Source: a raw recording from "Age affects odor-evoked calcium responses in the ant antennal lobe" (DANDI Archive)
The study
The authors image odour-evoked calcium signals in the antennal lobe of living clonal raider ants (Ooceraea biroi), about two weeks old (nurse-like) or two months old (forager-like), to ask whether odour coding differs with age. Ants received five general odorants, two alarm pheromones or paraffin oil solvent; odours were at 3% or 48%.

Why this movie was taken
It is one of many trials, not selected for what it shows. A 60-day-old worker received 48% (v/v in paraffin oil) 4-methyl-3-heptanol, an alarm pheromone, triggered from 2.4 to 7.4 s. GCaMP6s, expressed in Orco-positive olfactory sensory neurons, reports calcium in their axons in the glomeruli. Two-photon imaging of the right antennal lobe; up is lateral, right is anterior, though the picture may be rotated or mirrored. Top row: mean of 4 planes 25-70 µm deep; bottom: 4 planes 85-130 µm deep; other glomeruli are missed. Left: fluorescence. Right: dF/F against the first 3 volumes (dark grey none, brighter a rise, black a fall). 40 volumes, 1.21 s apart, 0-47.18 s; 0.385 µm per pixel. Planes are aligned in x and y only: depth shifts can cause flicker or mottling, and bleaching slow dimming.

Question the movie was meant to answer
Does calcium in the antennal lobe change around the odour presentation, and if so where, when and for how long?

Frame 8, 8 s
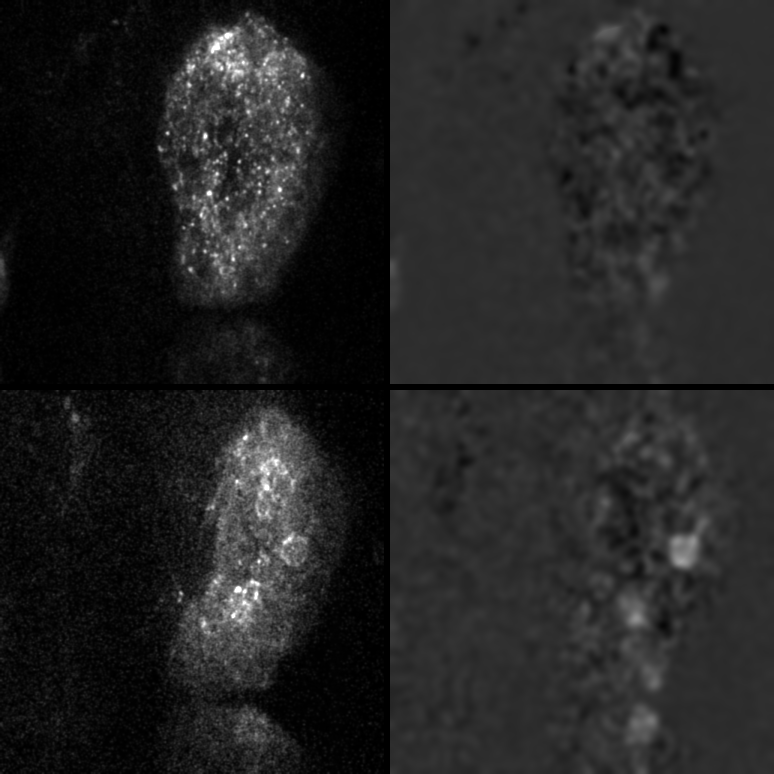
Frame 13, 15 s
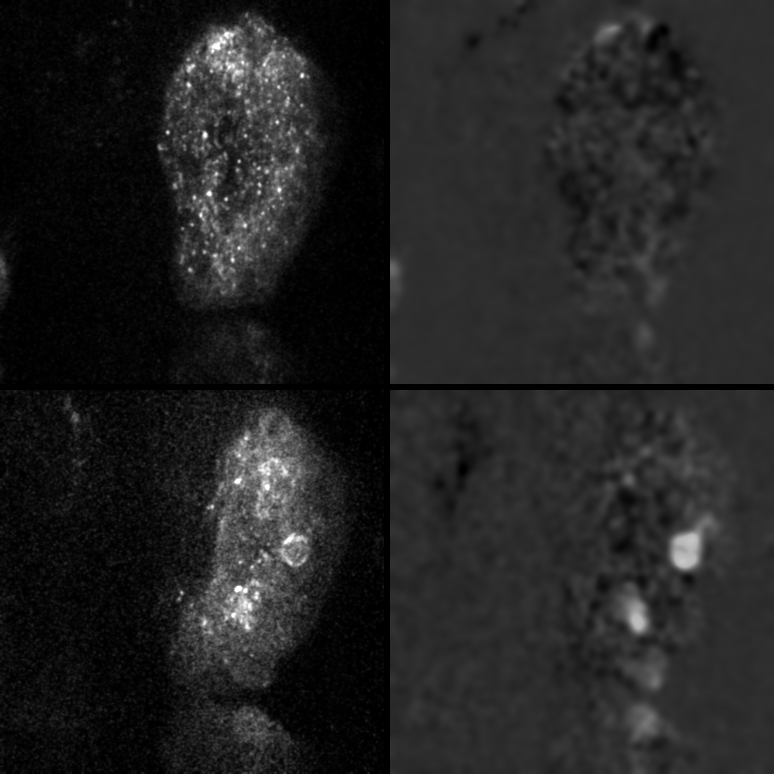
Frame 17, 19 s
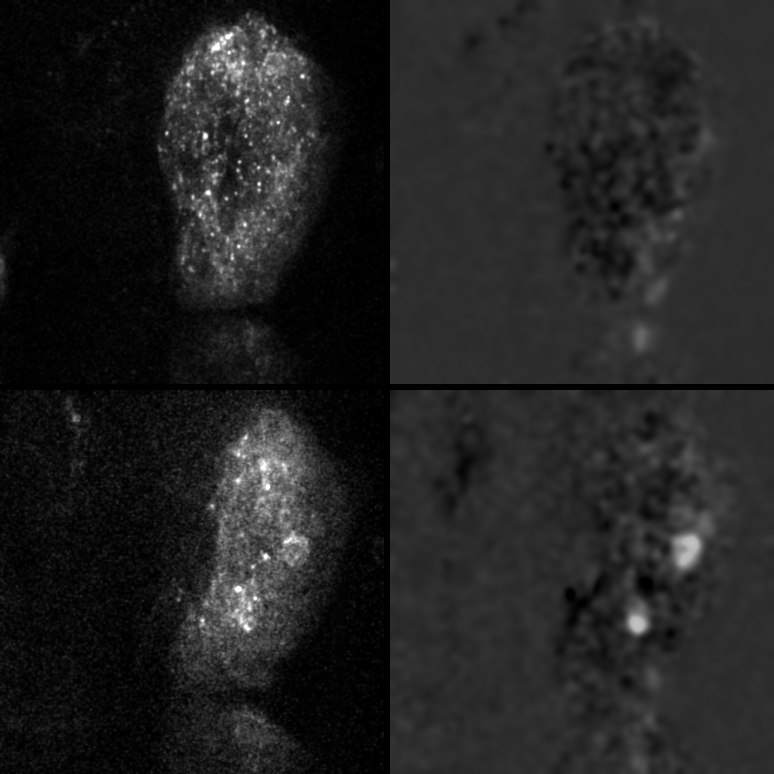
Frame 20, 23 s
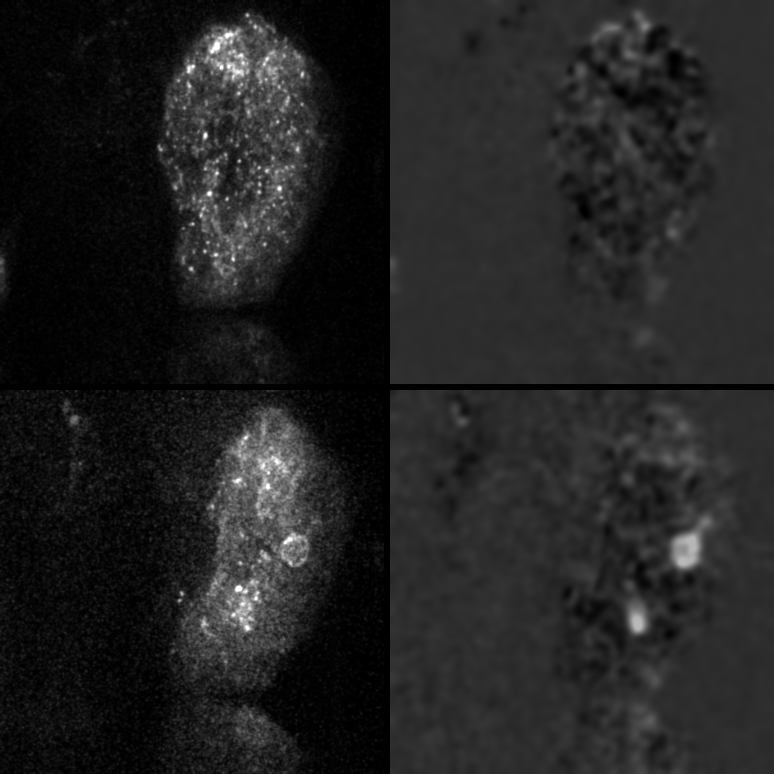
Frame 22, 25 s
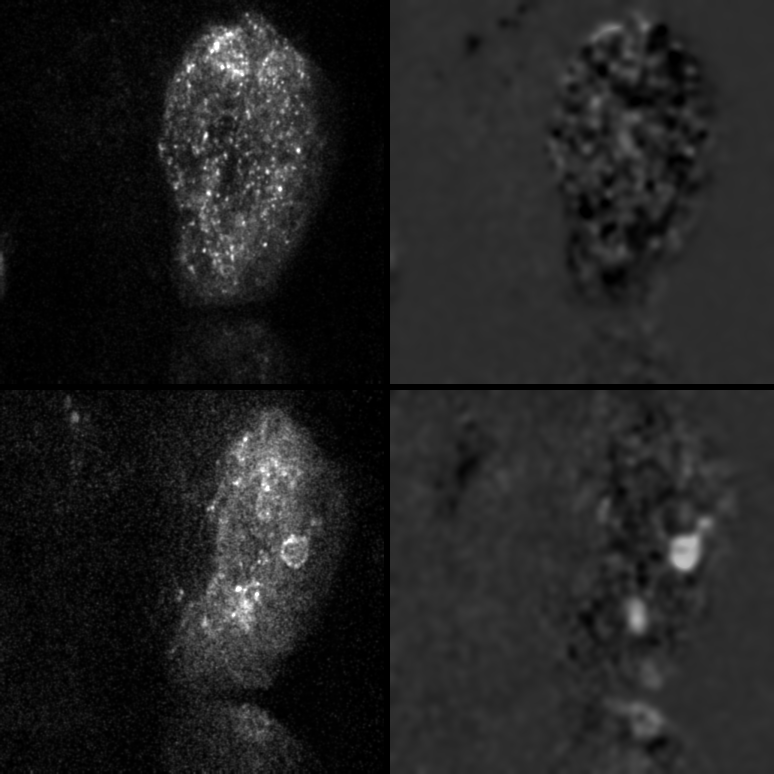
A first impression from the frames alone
Fast-on axons are also first to fade, which one shared odour profile and receptor affinity alone do not easily explain. Seen: the medial territory is near its full rise by 8 s and falls from 15 s, while the anterior glomerulus and core rise later and hold until about 20-23 s. Inference: if all neurons followed the same rising and falling concentration and differed only in affinity, the most sensitive should start first and stop last. The opposite order suggests different adaptation, receptor unbinding, sensillum clearance or presynaptic inhibition. The input could then carry a phasic onset signal and a tonic one in separate glomeruli. Movement blurs the medial trace after 19 s, but the fall from 15 to 18 s precedes that large shift.

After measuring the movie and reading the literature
Fast and slow alarm-scent signals in ant glomeruli
In two recordings of one ant smelling an alarm pheromone, some spots in its smell centre brightened faster and began to dim sooner than others, a difference in speed already known between smell channels in flies and other ants.

What could not be tested comes first: no 3D registration, no matching of glomeruli between ants, no odour sensor, no pulse-length series and no drug. Mechanism is therefore untested.

In two of two trials of one ant, medial spots respond to 4-methyl-3-heptanol with a steeper climb than an anterior glomerulus. In the main trial half-rise is 6.2 and 6.4 s in the medial spots, 7.7 s anterior and 8.6 s in the core; after correction for movement and nearby light it is 6.5, 6.8, 8.0 and 8.5 s. The start is not clearly earlier; the slope is. The repeat agrees, but the anterior glomerulus is only grazed there.

The earlier fade is weaker than it looked. Uncorrected, the medial spots are at 0.77 and 0.70 of plateau by 16-18 s while the others hold. Corrected, they are at 0.92 and 0.85 against 1.15 and 1.08, and the medial spot inside the lobe half-fades with the anterior glomerulus, at about 36-37 s. Averaging four planes with depth movement could thus have made part of the fade, though hardly the rise. Fitted decay constants even point the other way.

Across ants the order is not general. One other ant shows it weakly; in another the earliest glomerulus is among the most lasting, and the medial area rises last. That is clear support in one of three ants.

The first reader's negative argument holds for this ant. If all axons read one odour signal through fixed curves, the traces should return together. From 6-8 s to 17-22 s the medial spots stay level or drop slightly, while anterior and core gain 0.33 and 0.42; the gain is only 0.06 in the repeat.

The positive argument, separate phasic and tonic channels, goes beyond the data. Longer averaging alone makes a channel climb later and decline later. A filter of 2.5-4 s turns the medial trace into the other two. Fitted to the early part, it predicts the late part better than delay or scaling in six of six pairs, but often by little. Adaptation, inhibition and different odour arrival remain open. The spot beyond the gap may lie in the opposite lobe, judged by position only.

The nearest opened result is in flies, where receptor-axon calcium has glomerulus-specific filters; other ants show varied time courses in output neurons. The source plots alarm time series by caption but discusses decay only for 3-hexanone. What is left as new is one ant's alarm-pheromone example: a new case of a known kind.

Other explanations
1. Faster adaptation or presynaptic inhibition in P and M, about 20%. Subtracting an adapting component from the slow trace does worse than the filter (P from A 0.80, M from A 0.77, but 0.74 and 0.62 in the repeat against 0.85 and 0.83; targets differ in noise, so not a fair contest). No drug test exists. Fly axon calcium adapts little.
2. Different odour histories or antennae, about 15%. M lies across a dark gap from P (P y 272-300, gap about 308, M y 318-352) and may belong to the left lobe and left antenna, or another part of this lobe; unresolved. P is inside the lobe and shows the faster rise, so this cannot explain everything. A pure delay of about 2 s fits nearly as well. No odour sensor trace.
3. Depth motion, bleaching, mixed light or the 4-plane averaging, about 12% for the order and more for the size of the early fade. The faster rise survives correction; the half-fall of P does not. True 3D correction cannot be done on these averaged planes.
4. Indicator saturation in A and C, about 3%: it should make the rise look early, the opposite (inference).

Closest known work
Nearest: PMC6581506 (opened), Drosophila receptor-axon GCaMP with glomerulus-specific linear filters, VM5d slower than DM1 with two sensors. Same: fast and slow glomeruli in presynaptic calcium. Differs: fly, methyl acetate, flickering stimulus. Left as new: only that an alarm pheromone in an ant shows it in receptor axons, in one ant.
PMC5960692 (opened): fly receptor axons have odour- and glomerulus-specific on or prolonged responses. Differs: fly, general odours.
PMC2841603 (opened): Camponotus projection neurons; time to peak varies by glomerulus and odour, some phasic, some prolonged. Differs: output neurons, aliphatic odours.
PMC4735300 (opened): receptor-specific prolonged firing in flies.
PMC3499765 (opened): adaptation depends on receptor class.
PMC4994068 (opened): presynaptic GABA receptors sharpen axon voltage; calcium may outlast it.
PMC11265976 (source, opened): same data.
The source's ref. 18 (90-day-old ants) was searched for but not found in the open collection, so an earlier report there cannot be excluded.

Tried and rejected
Tests that could not be run: full 3D registration, matched glomeruli between ants, an odour sensor at the antenna, pulse length or dose series, sensillum recording, GABA receptor block, solvent control.
Came out against: half-fall of P after background and motion correction (36.2 against A 37.3 s) and the rise-fall order in rec_16042975.
Rejected: shared input with affinity only; motion or bleaching as cause of the faster rise; plane timing within a volume (9 steps, about 0.3 s); clearly earlier start of P and M than A.
Not relied on: double-exponential fits, where P and M had the longer decay constants in the main trial (25.6 and 29.0 s against A 18.4, C 16.5), opposite to early fading, M's fit was poor (R2 0.55) and one repeat fit ran away. Naming A, C or P as PGb, PGa or G1-G4 is not possible without figures.

